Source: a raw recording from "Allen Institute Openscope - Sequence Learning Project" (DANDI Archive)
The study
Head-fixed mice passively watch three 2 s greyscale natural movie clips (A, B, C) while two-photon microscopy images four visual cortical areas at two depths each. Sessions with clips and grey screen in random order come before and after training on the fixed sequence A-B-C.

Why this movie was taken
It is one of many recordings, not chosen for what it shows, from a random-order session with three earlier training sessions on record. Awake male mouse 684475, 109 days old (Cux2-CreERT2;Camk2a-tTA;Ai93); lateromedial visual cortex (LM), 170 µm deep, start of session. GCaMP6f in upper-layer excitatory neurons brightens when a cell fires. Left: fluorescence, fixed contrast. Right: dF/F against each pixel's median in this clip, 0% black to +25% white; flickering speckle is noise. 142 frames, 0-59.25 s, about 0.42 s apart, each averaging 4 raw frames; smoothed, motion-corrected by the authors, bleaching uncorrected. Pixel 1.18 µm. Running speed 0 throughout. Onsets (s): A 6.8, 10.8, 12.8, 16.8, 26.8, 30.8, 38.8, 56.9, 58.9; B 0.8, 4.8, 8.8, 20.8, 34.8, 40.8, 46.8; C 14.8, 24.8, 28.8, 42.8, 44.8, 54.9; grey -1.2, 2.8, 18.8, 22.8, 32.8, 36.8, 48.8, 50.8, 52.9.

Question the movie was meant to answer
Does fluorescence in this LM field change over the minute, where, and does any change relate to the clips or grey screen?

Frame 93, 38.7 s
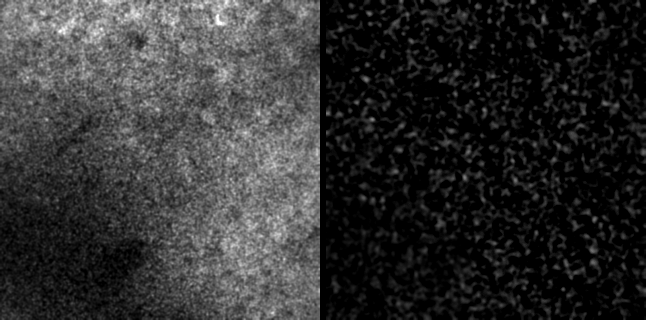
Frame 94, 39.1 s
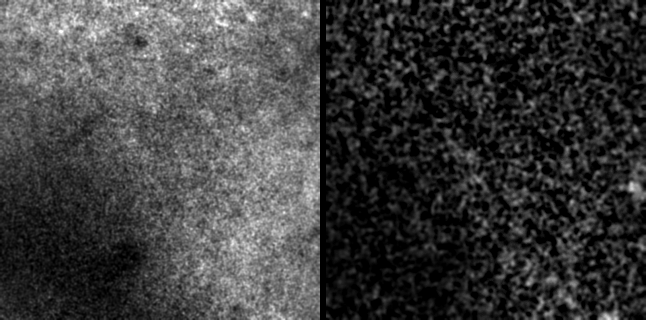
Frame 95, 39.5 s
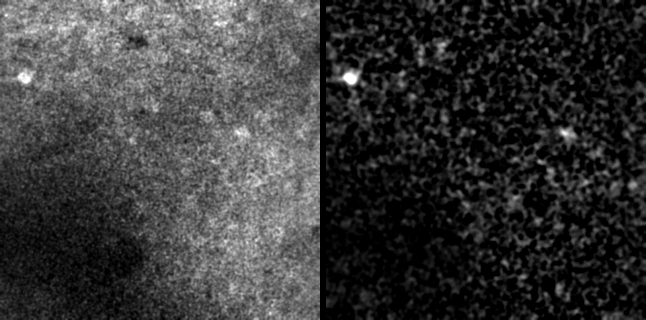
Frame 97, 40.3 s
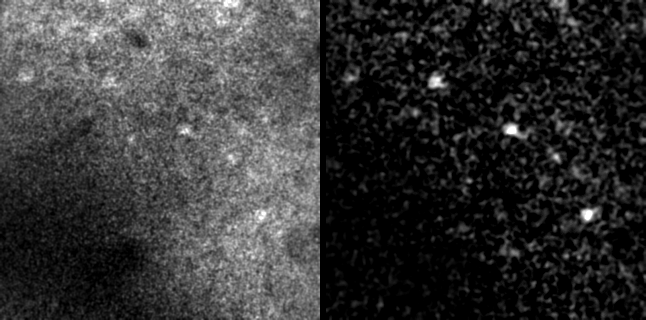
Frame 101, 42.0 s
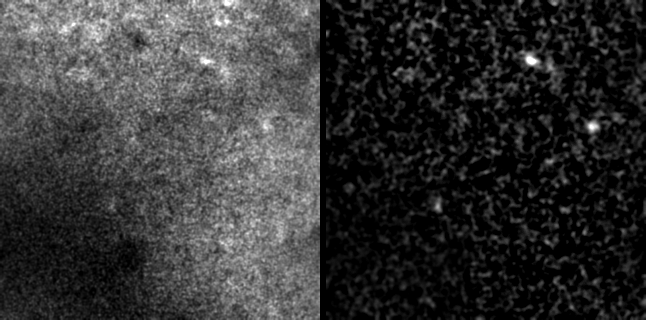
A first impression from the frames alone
The only full A-B-C run in the minute ends in an almost silent C. Seen: C at 42.8 s is almost empty (43.7 s is dark, with only edge sites at 42.9 s) and is the only C of six in which the shadowed-zone C cell fails. From the onset list, it is also the only C that follows B, and A 38.8, B 40.8, C 42.8 is the only complete trained sequence in the movie. The other Cs follow A, grey or C. The late-B neuron was at its strongest at 42.4 s, so the network was not generally unresponsive just before. Inference: a fully predicted C may be suppressed, or strong B activity may have adapted shared inputs. This is one case, and the early-C edge cell also seems absent in the next C, so a short lull in arousal or gaze is a serious alternative.

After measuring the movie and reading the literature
One quiet clip C, not a sequence effect
A patch of mouse visual cortex really was almost silent when film clip C ended the trained A-B-C order once, but the same late-C cell responded in the other random-order A-B-C filmed and in 8 of 9 training runs, so one missed response by cells that vary from showing to showing is the likelier reading.

First, what could not be tested: all C showings in the full session sorted by predecessor, sessions before training, and pupil or gaze. Only 59 s clips were available, so the cause stays unknown.

Seen: clip C at 42.8 s, the only complete A-B-C of this minute, was the emptiest clip, with one active site at onset and none above z 4 from 43.4 to 45.1 s. A late-C cell that rose 12-25 % in five Cs rose 3 % here, against noise of 1.7 %; an early-C cell failed too and both were weak in the next C. The other sites, however, were nearly as quiet in four of the five other Cs, so this is mainly the loss of two cells. Focus, position and frames were stable. Four-frame averaging could hide single spikes, but not responses of the usual size.

The reader proposed suppression of a predicted C, or adaptation by B, with a lull as alternative. The late-C cell could be registered in two other movies of the field. In the one other random-order A-B-C it rose 23.3 %, second of six, and the field had five active sites. In training it responded in 8 of 9 A-B-Cs, missing the first of them. Across both training movies 0 of 19 A-B-Cs were near-silent, while 4 of 21 Cs in other random-order movies were, none after B. The trained order is therefore not enough to silence this cell or field.

I favour ordinary variability, about 65 %. Sparse, time-locked movie responses with variable gain are known in mouse V1 (PMC8397750). A general lull is possible but not shown: other sites were not clearly quieter, and the late-C cell did not follow their activity significantly. In training its response rose with running, post hoc and confounded with time.

Evidence against my reading: C after B was below the movie's average in 4 of 6 showings, though not significantly (p 0.19 without this case), and a late-C cell in another mouse was weakest after B. The early-C cell was strong in 4 of 4 Cs after A and absent in 3 of 3 after B (p 0.029, post hoc). It also failed in grey-B-C, after C in 2 of 2 and after grey in 1 of 3. An effect of the immediate predecessor is thus open, about 25 % as a contributor; the learned triplet is about 4 %.

No source paper was found, and the record gives no such result. Expectation studies I opened used gratings in V1. One quiet showing adds nothing firm; the predecessor question merits a check in the full sessions.

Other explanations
1. Learned suppression of a fully predicted C: about 4 %. For: 1 of 2 random-order A-B-Cs. Against: the other was normal, and 8 of 9 training A-B-Cs drove the late-C cell. Not tested before training.
2. C weakened by an immediately preceding B (adaptation or scene transition), as a contributor: about 25 %. For: C after B relative to each movie's mean C mass was 0.22, 1.29, 1.29, 0.61, 0.49, 0.41, so 4 of 6 low (p 0.09 with the index case, 0.19 without). Late-C cells after B: 3.0 % (lowest of 6) here; 23.3 and 10.2 % (2nd and 5th of 6) in rec_16014986; 13.7 and 23.6 % (lowest and third-lowest of 7) for another cell in rec_16014811. Early-C cell: strong in 4 of 4 after A, absent in 0.4, 0.7, 0.6, i.e. 3 of 3 after B (Fisher p 0.029, post hoc). Against: two of six B-C showings were above average; the early-C cell was also weak in 2 of 2 after C and in 1 of 3 after grey.
3. General arousal or gaze lull alone: included in the main explanation; not separable.
4. Artefact: about 2 %. Focus, position and frames are stable and cells fire just before and after. Four-frame averaging, smoothing and the z>5 limit could hide single spikes, but the same processing shows the cell at 12-25 % in five other Cs.

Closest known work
Nearest: PMC8397750 (opened, passages): mouse V1 responses to repeated natural movies are sparse, time-locked episodes with variable gain. Same: fixed latency (about 1.6-1.9 s), variable gain. Differs: V1, no trained sequence. Left as new: nothing firm beyond one example in LM.
PMC10849505 (opened, passages): days of ABCD training, V1 layer 2/3; sparser responses, activity at omissions, no significant substitution error. Gratings; does not describe a silent final learned element in the passages read.
PMC12803279 (opened, passages): V1 oddball; repeated elements adapt, a predictable last B equals control. Gratings.
PMC9981605 (opened, passages): unexpected gratings enhanced in V1, adaptation and expectation combined in a model. Gratings.
Searches 27-28 for predecessor effects with natural clips: nothing closer, abstracts only.

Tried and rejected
- Drift, focus loss, repeated frames: none.
- Silence as a rule in A-B-C: not found. Silence after any B: not the rule, but a weak trend remains.
- My earlier wording that clip gaps are rare: withdrawn; 4 of 21 other Cs had at most 1 site.
- General lull: not shown by other-site activity or field fluorescence.
- Early-C measure by maximum in a 9 x 9 px box: noisy, replaced by a registered disc.
- A check failed after the registration step; redone as a check. The z column and the 'z<3' Fisher line of a check are mis-scaled and not used; its dF/F values are.
- Not testable: pupil, gaze, pre-training, remaining session.

